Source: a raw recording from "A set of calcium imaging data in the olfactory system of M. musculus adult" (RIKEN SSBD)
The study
In vivo two-photon GCaMP imaging of sensory neurons, their axon terminals in glomeruli, and mitral/tufted cells in adult mice, comparing activity during nasal airflow and during odors at several dilutions.

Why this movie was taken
It is one odor trial of many in that collection. A living, tracheotomized mouse receives cinnamaldehyde (1:1000, inferred from the file name) under artificial sniffing, about one cycle per 0.6 s (inferred). GCaMP3 (brighter when calcium rises) is in mitral/tufted cells, probably their dendrites in glomeruli (inferred). Both panels show the same 509 x 509 µm field, 1.99 µm per pixel. Left: fluorescence in gray. Right: dF/F against the mean of 48-53 s, 4 µm blur; black no change, red +30%, yellow +80%, white +150% or more, blue -25%, cyan -50%. 88 frames, 0.429 s apart, 3-frame running mean, cover 39.9 to 77.3 s of an 81 s recording. Stimulus times are not recorded; onset near 55 s is inferred from signal timing in sampled trials. No motion or bleaching correction; sniffs are not resolved and fast flicker or banding may be aliasing.

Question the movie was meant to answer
Does mitral/tufted cell calcium signal change around odor delivery, and if so where, when and in which direction?

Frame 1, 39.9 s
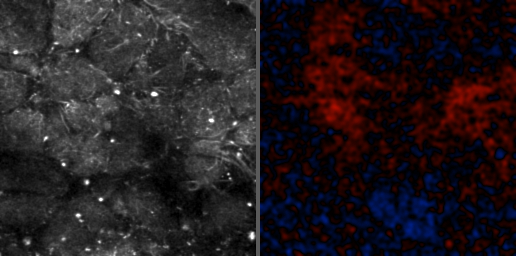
The dorsal olfactory bulb's input layer is at work here. Sensory axons expressing the same odorant receptor converge on a glomerulus and release glutamate onto the apical dendritic tufts of mitral and tufted cells, while periglomerular and other local interneurons inhibit both sides. GCaMP3 sits only in the mitral/tufted cells, so the rounded, grainy domains roughly 60–150 µm across are probably their tufts filling individual glomeruli. Thin fibers coursing along the borders are probably dendrites, and the dark gaps probably hold unlabelled interneurons and vessels. The small, very bright spots could be overfilled or autofluorescent cells.

Cinnamaldehyde will test which glomeruli gain calcium through receptor drive and which lose it through inhibition. The pre-odor state need not be silent: in other rodent preparations airflow alone excites sensory axons in about half of the glomeruli (reviewed in PMC13116878).

The bulb is probably still in that state, about 15 s before the inferred onset. Calcium is not uniform: tufts in two broad areas, each spanning several glomeruli, sit about 9% above their 48–53 s level, and a lower group sits about 6% below it. An area that wide suggests drive shared by many glomeruli, perhaps airflow, rather than one receptor's input, although slight focus drift could contribute. The fine speckle elsewhere is mostly noise.

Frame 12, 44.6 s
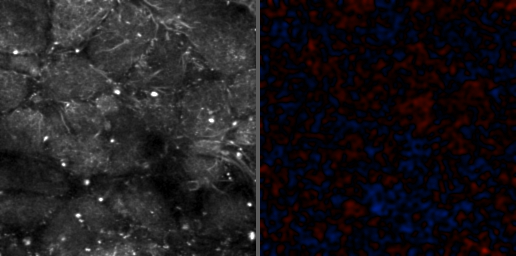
The mitral/tufted tufts settle close to their reference calcium level, with no sustained rise or fall that would mark an odor response. The two raised areas had mostly faded within about a second, and so had the group below reference. Afterwards only faint patches, within about 5% of reference, come and go in shifting places and in both directions. One weak patch lies in the central tufts now, and a faint dip has returned in the lower group.

The larger deviations were therefore brief. GCaMP3 signals can decay in roughly this time, so a short burst of input shared by several neighbouring glomeruli is possible, probably from airflow or spontaneous sensory release. Aliased sniff-locked activity or small axial movement could look similar, although the dendrites and cell-like spots stay in place. Any odor response must outlast or exceed this restless baseline.

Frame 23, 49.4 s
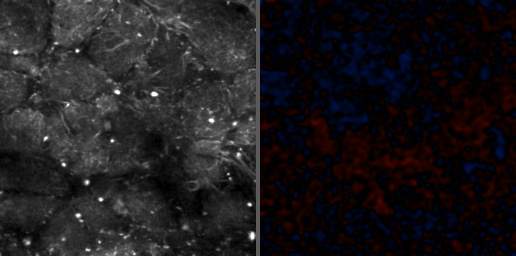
The mitral/tufted tufts are still at baseline, with no glomerulus entering a sustained rise or fall. Calcium signal wavers weakly in both directions: at 47.6 s tufts in the upper-middle of the field sit slightly above reference and those below slightly under it, and by 49.4 s this has roughly reversed.

The present rise crosses several glomerular borders, which argues against input to one receptor-defined glomerulus. A weak sniff-coupled drive shared by many glomeruli would produce it, since rows are scanned at different sniff phases. The baseline supports this: part of its flicker repeats about every 1.5 s, as 0.6 s sniffs would when sampled at this frame rate, and its phase shifts steadily from row to row across the whole width of the field.

One small domain among the lower tufts does seem to recur, dipping by about 4% at 44.6 and 47.6 s and sitting about 3% high now. It may receive stronger airflow-related input or inhibition, but this is a guess, as noise or axial movement could do the same. These frames now fall within the reference window, so near-zero values are partly built in.

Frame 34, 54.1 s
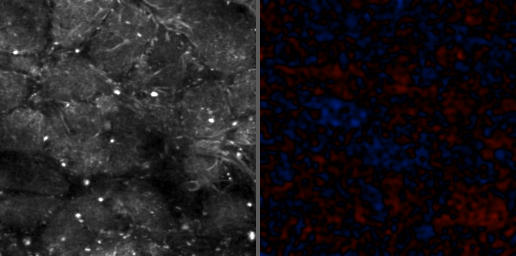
One glomerulus's mitral/tufted tufts now waver as a unit, while the bulb still shows no sustained odor response. In the left-central field, a sharply bounded domain about 80 µm wide dips by about 5% at 50.2 s, rises to about +5% at 51.9–52.4 s, and falls back by 53.2 s, dipping again now. A neighbouring domain nearer the center dips at 51.1 s and rises at 53.2 s, about a second later.

Input confined to single glomeruli therefore exists beside the field-wide wavering: sister cells sharing one receptor's axons would rise and fall together inside such a border. Airflow-driven or spontaneous input differing in strength and timing between glomeruli is probable, with local inhibition perhaps sharpening the dips. Row banding or axial drift fits this sharp outline poorly, and the swing takes about 4 s, too slow for aliased 0.6 s sniffs, which would repeat about every 1.5 s. The reference averages over both dip and rise, so the dips need not mean active suppression. The lift of about 2% among the tufts at lower right is too weak and new to call odor onset.

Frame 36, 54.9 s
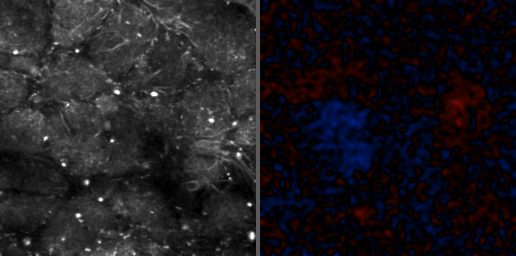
Mitral/tufted tufts in the left-central field lose calcium together. The dip fills down from the domain that was wavering into the tufts below it, covering roughly 80 by 140 µm by 54.9 s at only about −5 to −6%. It is broader and more uniform than the earlier dips, but because only the upper part rose at 52.4 s, this could be two neighbouring glomeruli rather than one large one. The downward spread need not be a travelling signal, since rows sampled at different sniff phases could produce it.

Reduced airflow-driven glutamate release would suffice; periglomerular or short-axon-cell inhibition is also possible. The fall began by 54.1 s, before the inferred odor onset, which favours a continuing baseline swing.

Across the field, a right-central glomerulus rises by about 4% at 54.9 s, having shown nothing coherent at 54.5 s. It could be an early excitatory response, but it is no larger than the baseline swings, and frame averaging blurs its start, so it must persist to count. The lower-right lift has largely faded, so it was not a sustained odor response.

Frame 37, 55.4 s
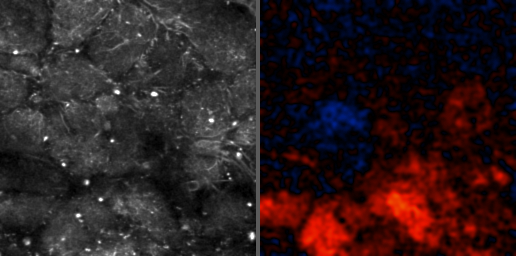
Cinnamaldehyde has probably reached the nose: mitral/tufted tufts in several lower glomeruli gain calcium together within one frame interval, far beyond the baseline swings. The lower-central and the bottom-left tufts lead at about +25–28%, brightening in the raw fluorescence too, and the lower-left group reaches about +17%. Odor-bound receptors would make the sensory axons release glutamate onto these tufts, and calcium would enter through glutamate receptors and voltage-gated channels. The weaker rise between the strong domains may come from lateral dendrites, less sensitive glomeruli or out-of-focus light.

The apparent restriction to lower glomeruli is not yet tuning: if odor arrived partway through a scan, rows scanned later would respond first. Running averaging also dilutes the true step and can bring its start forward by one frame.

The right-central glomerulus rises slightly further, to about +7%, and fills out its outline, which supports a real response. The left-central tufts stay about 7% below reference in their upper part, while the lower part has nearly recovered. Since that dip came first, it is not evidence of odor-evoked inhibition.

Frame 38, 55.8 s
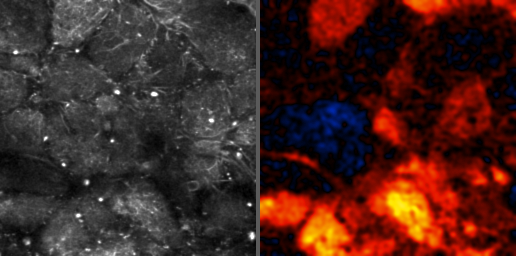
Cinnamaldehyde's excitatory response strengthens and becomes a glomerular map. The lower-central mitral/tufted tufts climb to roughly +60%, and the two groups to their left to about +40–55%. This fits continuing receptor-driven glutamate release and calcium building up in GCaMP3, although running averaging smooths the rise. New domains join along the upper edge at about +20–35%, as does a compact central one about 55 by 75 µm. They follow by a single frame, so the lower-first onset was probably scan timing rather than earlier recruitment. Selectivity is now clearer, because quiet glomeruli lie at the same scan level as active ones.

A thin fiber at the lower left also brightens, probably a dendrite carrying calcium from mitral/tufted firing; the tissue has not shifted measurably, so movement is an unlikely cause.

The left-central tufts stay about 4% below reference, and a slight decrease now appears in the neighbouring glomerulus to the left, which had been at reference. Odor-recruited inhibition or lost airflow drive may be starting there, but the earlier baseline swing remains a rival explanation for the left-central part.

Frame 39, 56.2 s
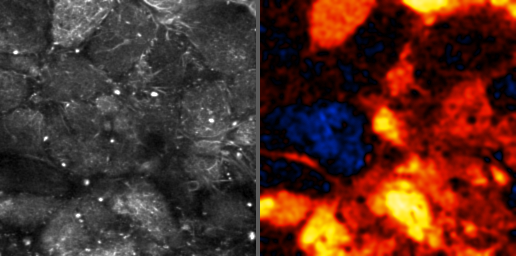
Cinnamaldehyde's excitatory map is still building. The compact central glomerulus's mitral/tufted tufts roughly double their rise to nearly +60%, and the domain just above them, barely raised before, becomes a distinct active patch at about +30%. The lower-central tufts reach about +85% in their core, and those on the upper edge strengthen too. The right-central glomerulus gains much less, about +23%, probably because its receptor is weakly driven or local inhibition restrains it. Three-frame averaging turns even an abrupt step into a ramp like this, so the climb does not give the true rate of calcium entry.

Within the right-central glomerulus, one very bright spot leaves a dark hole in the response, as an autofluorescent or saturated, unresponsive structure would.

The left-central tufts drop slightly further, to about −7%, within a clearer outline, and the glomerulus to their left reaches about −4%. The left-central dip has lasted about 2 s, longer than the earlier ones, and it deepens and widens as excitation grows. Odor-recruited periglomerular or short-axon-cell inhibition is therefore more plausible, although its pre-odor start still leaves a baseline contribution possible.

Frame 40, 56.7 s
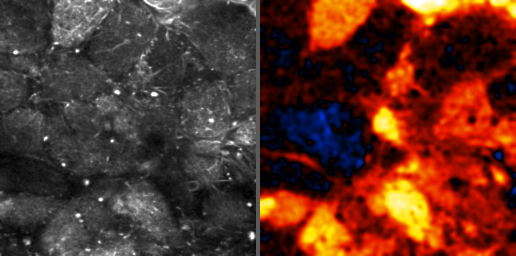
Cinnamaldehyde's excited glomeruli now separate by time course. The lower mitral/tufted tufts that appeared first have levelled off, the lower-central core near +87%, while the compact central glomerulus reaches about +75–80% and the top-edge tufts pass +100%. The domain above the central glomerulus also strengthens, to about +40%.

The right-central tufts rise more evenly to about +32%. Most of this upper and central growth follows the lower tufts by one frame, as three-frame averaging of the same odor step would, so it need not mean slower recruitment. A group at the right edge behaves differently: it doubles to only about +40% and is still climbing steeply. Its sensory input may build up over successive sniffs; in other work, successive inhalations did recruit glutamate input gradually in some glomeruli and adapt it in others (PMC8059884). The large glomerulus above the right-central one stays near reference, so the spread is still selective.

The left-central decrease persists, slightly shallower in its lower part and nearly gone at its upper right, while excitation grows elsewhere. That weakens my suggestion that the two deepen together; sustained inhibition remains possible, but so does a continuing baseline dip.

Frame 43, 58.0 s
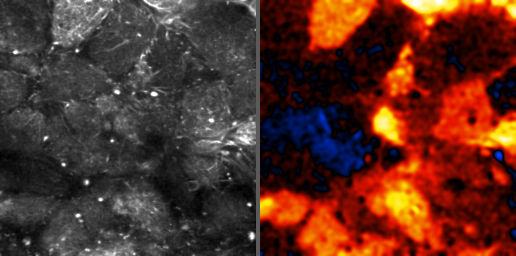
Cinnamaldehyde's excited glomeruli now run in opposite directions. The early-responding lower mitral/tufted tufts pass their peak: the lower-central core slips from about +87% to +62%, and the bottom-left group from about +62% to +43%. The right-edge tufts instead climb steadily from about +40% to beyond +80%, brightening in raw fluorescence too, while the compact central and upper-left glomeruli hold near +80% and +50%. A falling odor concentration or bleaching alone would not split them this way. Receptor adaptation or GABAergic feedback onto sensory terminals could curb the early group, with slower recruitment at the right edge; the tissue has shifted by well under a micrometer, so drift explains little of it.

The diffuse rise at lower right fades with the lower-central peak, as does the thin lower-left fiber, so both probably reflect the early burst of dendritic activity or light scattered from it.

The left-central decrease changes place: its upper right, part of the domain that dipped before odor, returns close to reference, while its lower part deepens to about −8% and the neighbour on its left holds near −5%. The shift makes a lingering baseline swing a poor explanation. Odor-recruited inhibition or lost airflow drive fits better; in other work, suppressed mitral/tufted calcium mostly came with less glutamate input (PMC8059884).

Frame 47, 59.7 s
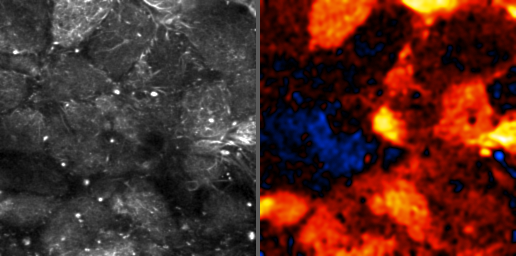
Cinnamaldehyde's drive is adapting glomerulus by glomerulus. The lower-central mitral/tufted tufts lose calcium smoothly, to about +45%, and the lower-left tufts decline less. This is slower than GCaMP3 would probably decay if input stopped, so sensory axons are probably still releasing glutamate, but less of it. The compact central glomerulus begins to slip, from about +80% to +67%, while the right-central one holds at about +36%, which argues against a uniform loss of odor or bleaching alone.

The domain above the central glomerulus also fades, from about +47% to +30%, so decline is not confined to the lower glomeruli. Receptor adaptation or presynaptic inhibition differing between glomeruli could explain this.

The right-edge tufts peak just above +90% near 58.8 s and then stay high. A small rise and dip lie side by side below them, so slight movement may distort that border, though lateral drift is under half a micrometer. The left-central decrease persists at about −8% in its lower part and −5% in the neighbour to the left, as sustained inhibition or reduced sensory drive would predict.

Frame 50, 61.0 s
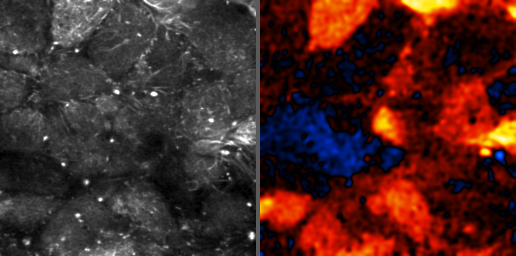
The odor response is now weakening in glomeruli that had been holding. The compact central glomerulus's mitral/tufted tufts lose calcium, from about +67% to +47%, and the right-central tufts slip from about +36% to +26%. The lower-central tufts continue down to roughly +35%. This weakens my argument that steady glomeruli exclude a general loss of drive: falling odor concentration, or adaptation reaching other receptors, could now contribute. Still, the right-edge and top-edge tufts stay near +80% and the upper-left glomerulus near +40%, so receptor input probably persists.

The left-central decrease becomes more continuous, reaching about −10% in its lower part, and a small region beneath the central glomerulus falls to about −5%. Interneuron inhibition outlasting peak excitation is possible. However, the weak diffuse signal between glomeruli also fades, so less out-of-focus light from active tufts could expose the decrease without any stronger inhibition. Bleaching is unlikely, because a quiet glomerulus just above stays at reference.

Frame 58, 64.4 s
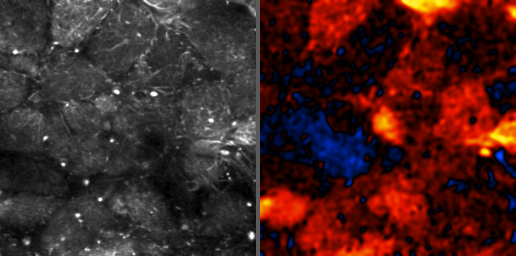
Cinnamaldehyde's response keeps adapting unevenly. The lower-central mitral/tufted tufts fall gradually to about +22%, and the large upper-left glomerulus drops from about +40% to +21%, mostly after 62.5 s. The compact central tufts instead waver around +40%, the right-central ones hold near +25%, and the top- and right-edge groups, though declining, remain near +60%. Receptor adaptation or presynaptic inhibition differing between glomeruli fits better than a general loss of drive, with odor probably still present.

Two domains move the other way. A small glomerulus at the upper left of the compact one climbs from about +10% to +18%, and a group of tufts right of the domain above it grows slightly from about +10% to +12%, well beyond baseline wavering. Scattered light should fade with the strongly active neighbours, so these tufts are probably gaining their own input, through slow recruitment or through disinhibition as neighbours adapt.

The left-central decrease keeps its lower core at about −10%, while the neighbour on its left eases slightly, from about −6% to −4%. Sustained inhibition or reduced sensory drive in the core remains likely.

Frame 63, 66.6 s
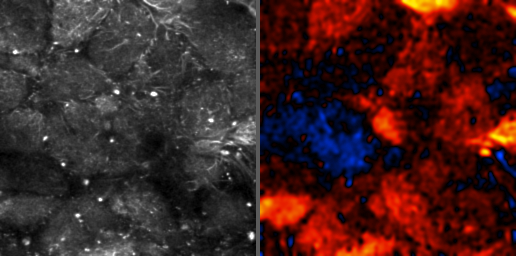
Cinnamaldehyde-evoked activity continues, but the decline has moved to glomeruli that had been holding. The compact central glomerulus's mitral/tufted tufts fall from about +40% to +30%, mostly by 65.3 s, and the right-central tufts slip from about +23% to +16%. The lower-central tufts, which declined earlier, now stay near +21%, and the lower-left tufts hold near +35%. Sensory input to the lower glomeruli has probably adapted to a lower, sustained release, while others are still adapting. If odor had stopped everywhere, these tufts should decay together, and the top- and right-edge groups remain near +55%.

The left-central decrease strengthens to about −13% in its lower part around 65.3 s, and the neighbour on its left returns to about −6%, so its easing was only a fluctuation. The core has stayed low for several seconds while its edge waxes and wanes. Persistent inhibition or reduced sensory drive, overlaid on weak baseline swings, would fit; a quiet glomerulus just above stays at reference, so bleaching adds little.

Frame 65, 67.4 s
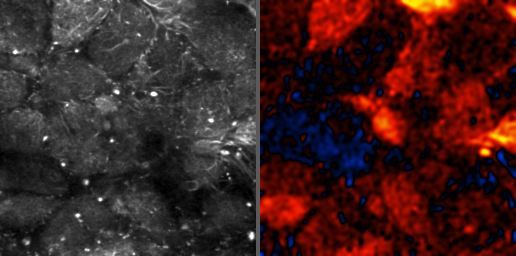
The lower mitral/tufted tufts resume losing calcium. The lower-left tufts drop from about +37% to +23%, the bottom-left ones from about +23% to +10%, the lower-central ones slip to about +15%, and the tufts between and below them fade too. Meanwhile the upper-left glomerulus regains a little signal and fills out its outline, the compact central tufts hold near +32%, and the small glomerulus at its upper left climbs to about +24%. Sensory input may therefore be falling again in the lower glomeruli. The lower glomeruli also led by one frame at onset, so a change arriving partway through a scan would look like this.

The left-central decrease becomes shallower, about −3% overall, including in its core, and its upper part lies close to reference. Less interneuron inhibition or some recovered sensory drive would do this, and progressive bleaching would not. With excitation and suppression both easing, odor could be starting to clear, but the top- and right-edge tufts stay high and earlier retreats of this decrease reversed.

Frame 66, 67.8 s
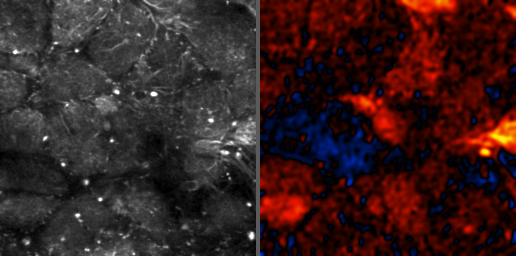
Several mitral/tufted tuft groups lose calcium abruptly, in the first fall to include the upper glomeruli. The upper-left glomerulus drops from about +22% to +10%, the compact central one from about +32% to +20%, the right-central one from about +17% to +10%, and the top-edge tufts from about +57% to +34%. They follow the lower glomeruli by one frame, the same order as at onset, so scan timing can join these falls into one event.

Reduced sensory glutamate release, perhaps as odor begins to clear, would explain so broad a loss better than slow receptor adaptation. It is not a uniform shutdown: the small glomerulus at the upper left of the compact one holds near +26%, tufts right of the domain above it still rise slightly, and the right-edge tufts stay near +55%. Scan timing cannot easily explain the contrast between adjacent central domains; slower-building input or disinhibition of these late-climbing tufts could.

The left-central decrease persists at about −4%. Inhibition may outlast the falling excitation, or its own sensory drive may remain low.

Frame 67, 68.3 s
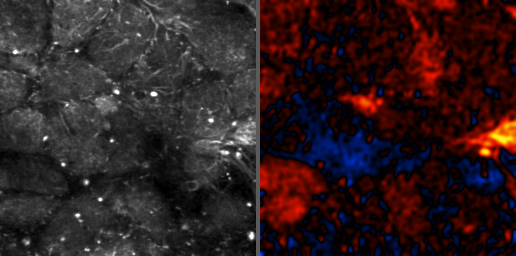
Receptor drive is probably collapsing, most simply because cinnamaldehyde is clearing. The compact central glomerulus's mitral/tufted tufts fall from about +20% to +5%, having stood at +32% less than a second earlier, and the top-edge tufts drop from about +34% to +13%. That is much faster than their earlier adaptation. GCaMP3 decay and frame averaging could blur an even sharper stop in glutamate release into this fall.

The bulb does not switch off uniformly. A large oval glomerulus at the left edge, dim at rest and barely responsive during odor, gains calcium to about +14% and fills out to a sharp border, while the excited lower-left tufts beneath it fade toward +16%. An odor-offset response or release from inhibition is likely there; the same glomerulus does this in two repeats, so a chance baseline swing is not. The small glomerulus at the upper left of the compact one and the right-edge tufts stay raised; slower calcium clearance or lasting input could hold them up.

The left-central decrease keeps its core and extends beneath the compact glomerulus, while its left neighbour comes back to reference. Suppression therefore ends with excitation in one glomerulus and may outlast it in the other.

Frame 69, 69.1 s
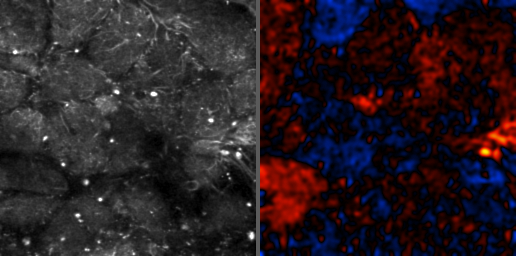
Odor drive is probably ending across most of the bulb, and some formerly excited glomeruli now undershoot baseline. Two mitral/tufted tuft groups along the upper edge fall below reference within about half a second, and the left one reaches about −10% within a clear border. Bleaching should not single out these domains while neighbours stay slightly raised. Adapted sensory axons that no longer answer airflow, lingering GABAergic inhibition, or hyperpolarization after strong firing could all produce this undershoot; it recurs in the same glomeruli in two repeats, so chance drift is unlikely.

The right-edge tufts finally drop, from about +57% to +26%, and the small glomerulus at the upper left of the compact one and the lower-central tufts also fade. One bright body beside the right-edge tufts barely changes, as a cell body clearing calcium more slowly would, although slight movement is possible there.

The oval glomerulus at the left edge holds about +16% within a sharp border, while the tufts below it keep about +19%. An offset response or disinhibition is likelier than lingering odor in the oval one. The left neighbour of the left-central tufts crosses above reference, from about 0 to +4%, a small rebound after its suppression, while the left-central decrease itself persists at about −5%.

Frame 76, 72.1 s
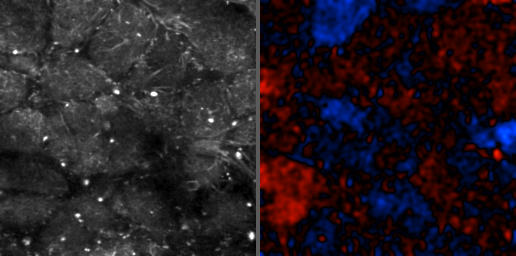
The bulb passes from odor-driven excitation into a patchwork of after-effects. The right-edge mitral/tufted tufts, last to lose their response, cross below reference by 70.4 s, reach about −20% by 71.3 s, and stay there. The small glomerulus at the upper left of the compact one fades to near reference by about 70.4 s, and the lower-central tufts begin a dip of about 5%. The left upper-edge undershoot persists at about −11% with a sharp border, while its right neighbour begins to recover. Lingering GABAergic inhibition, hyperpolarization or adapted airflow-driven input could keep calcium low; repeats show the same right-edge fall, so axial drift is at most a contributor.

The bright body beside those tufts now dims steadily, from about +50% to near reference, consistent with a cell body clearing calcium slowly, though focus shift remains possible.

The oval glomerulus at the left edge declines only slowly, from about +16% to +13%, favouring sustained post-odor drive or disinhibition over slow clearance, and the left-central tufts' left neighbour stays slightly raised after its odor-time decrease. The left-central decrease moves: its upper part, near reference for much of the odor response, falls to about −10% around 71 s, while its lower core eases toward −3% by 72.1 s. These parts probably have separate input, so the upper dip looks like an after-effect rather than the same suppression continuing.

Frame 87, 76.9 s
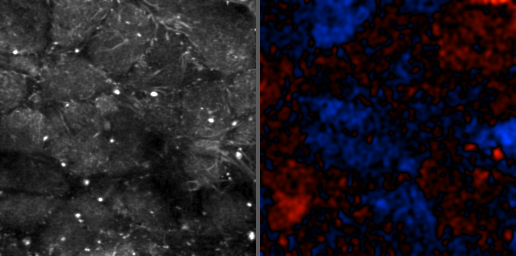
The bulb's after-effects now relax slowly and unevenly rather than returning to baseline. In the oval glomerulus at the left edge, the mitral/tufted tufts fade from about +13% to +5% over 4–5 s, while the compact group below stays near +15%, dipping around 75–76 s. The split follows a seam in resting fluorescence, so these are probably two neighbouring glomeruli with different histories: the upper was nearly silent during odor and the lower was excited. Both outlast the fast fall of other glomeruli, favouring dwindling post-odor drive or fading disinhibition over calcium clearance.

The left-central decrease is now mainly in its upper part, about −13% near 73–74 s, with the lower core refilling to about −8% at 73.0 s; both become shallower by 76.4 s. The upper-edge undershoot changes little, the right-edge one stays near −20%, and the lower-central dip becomes a defined domain at about −5%. Suppression lasting about 8 s beyond excitation is long for a single inhibitory event. Persistently reduced airflow-driven input or prolonged interneuron inhibition could sustain it. Bleaching is unlikely, since quiet glomeruli sit at or slightly above reference, although slight focus change may contribute at the right edge, where a small rise and dip remain paired.

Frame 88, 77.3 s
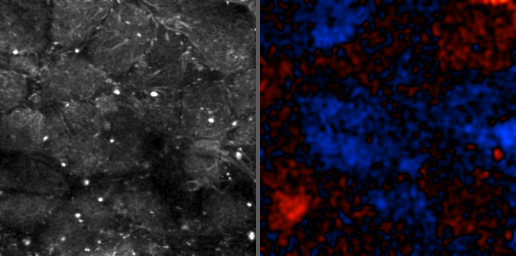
The bulb ends the movie still off baseline, with a weak calcium decrease now shared by several glomeruli. The left-central mitral/tufted tufts lose calcium again, to about −9%, and their decrease becomes more continuous, so the easing before 76.9 s did not last. At the same moment the right-central tufts, excited during odor, slip to about −6%, joining the decrease at the right edge.

Because these groups share a scan level, sniff-phase banding of a common airflow-driven input explains this one-frame change better than new inhibition in each glomerulus. The lower-central and upper-edge dips change little, while the compact lower-left tufts rise slightly to about +19%, so the glomerular after-effects remain distinct.

Across the trial, cinnamaldehyde probably drove selective excitation from about 55 s until 68–71 s, followed by mixed undershoots, an offset rise and slow recovery. The low left-central region was not one event: its upper part dipped before odor and again from about 70 s, while its lower part and the glomerulus to its left were low mainly during odor. Repeats of this trial show the left neighbour's decrease starting with odor and ending with it, so suppression by odor is well supported there. Its mechanism, inhibition or lost airflow drive, remains open.

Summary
In the olfactory bulb, sensory axons sharing one receptor excite mitral/tufted tufts within a glomerulus, while local interneurons restrain both. GCaMP3 in these cells, probably in their tufts, first showed swings of up to about 10%, partly sniff-locked, including one confined to a left-central glomerulus at 50–55 s. From about 55.4 s, cinnamaldehyde probably drove selective glutamate release. Lower glomeruli led by one frame, probably scan timing; upper-edge and central ones followed, while right-edge tufts climbed slowly to about +90% at 58.8 s. Activity then diverged: lower tufts declined from about 57 s, compact central and edge groups held longer, and a small glomerulus beside the compact one rose until 68 s. This fits glomerulus-specific adaptation and recruitment. Calcium meanwhile fell by about 5–10% in the lower left-central tufts and their left neighbour. Most excitation collapsed between 67.4 and 71 s, lower glomeruli again first by one frame, probably as odor cleared. Upper-left and right-edge tufts then undershot to about −10% and −20%, the left neighbour rebounded slightly, and an oval left-edge glomerulus, nearly silent during odor, rose to about +16% and faded slowly.

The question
Yes, mitral/tufted calcium changes around the inferred odor delivery, in both directions. Lower glomeruli rise at 55.4 s; by 59.7 s upper-left, top-edge, central, right-central and right-edge glomeruli are active beside quiet ones, far above the 39.9 s baseline. Excitation is reduced at 67.8 s and largely gone by 71 s. Decreases are small. The upper left-central dip at 54.9 s began before excitation and is not attributable to odor, but the decrease at 59.7 s lies lower and in the left neighbour. Two repeat trials in the same field show that neighbour at reference before odor, about 4–6% low during it and raised afterwards. They also show the same excited map, undershoots and offset rise, so these are reproducible rather than chance drift, and quiet glomeruli do not darken as bleaching would require. Without recorded stimulus times, exact latency remains unknown.

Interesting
1. Glomeruli moved in opposite directions during the response: around 58 s lower tufts declined while right-edge tufts climbed, and a small glomerulus beside the compact one kept rising later. Receptors may differ in sensitivity and adaptation, or axon terminals in presynaptic inhibition. Confidence is high for the divergence, which recurs in both repeats, low for the mechanism. Image axon terminals and tufts together across dilutions, with GABA-B receptors blocked.

2. One left-central region showed different decreases in its parts: an upper dip before odor and again from about 70 s, and lower and left-neighbour decreases during odor. Odor may suppress airflow-driven input, or interneurons may inhibit the tufts; other work mostly found glutamate input falling together with mitral/tufted calcium (PMC8059884). Confidence is high for the odor-time decrease in the left neighbour, moderate below, low for the mechanism. Compare blank and odor trials, with airflow on or off, sniff-locked imaging and a glutamate sensor.

3. After-effects split: strongly excited upper-left and right-edge tufts undershot, while the oval left-edge glomerulus responded mainly at odor offset. Adapted airflow input, lingering inhibition or disinhibition could contribute. Confidence is high that they follow odor, since they recur, and low on cause; slight movement may distort the right edge. Record longer with measured odor concentration and vary odor duration.

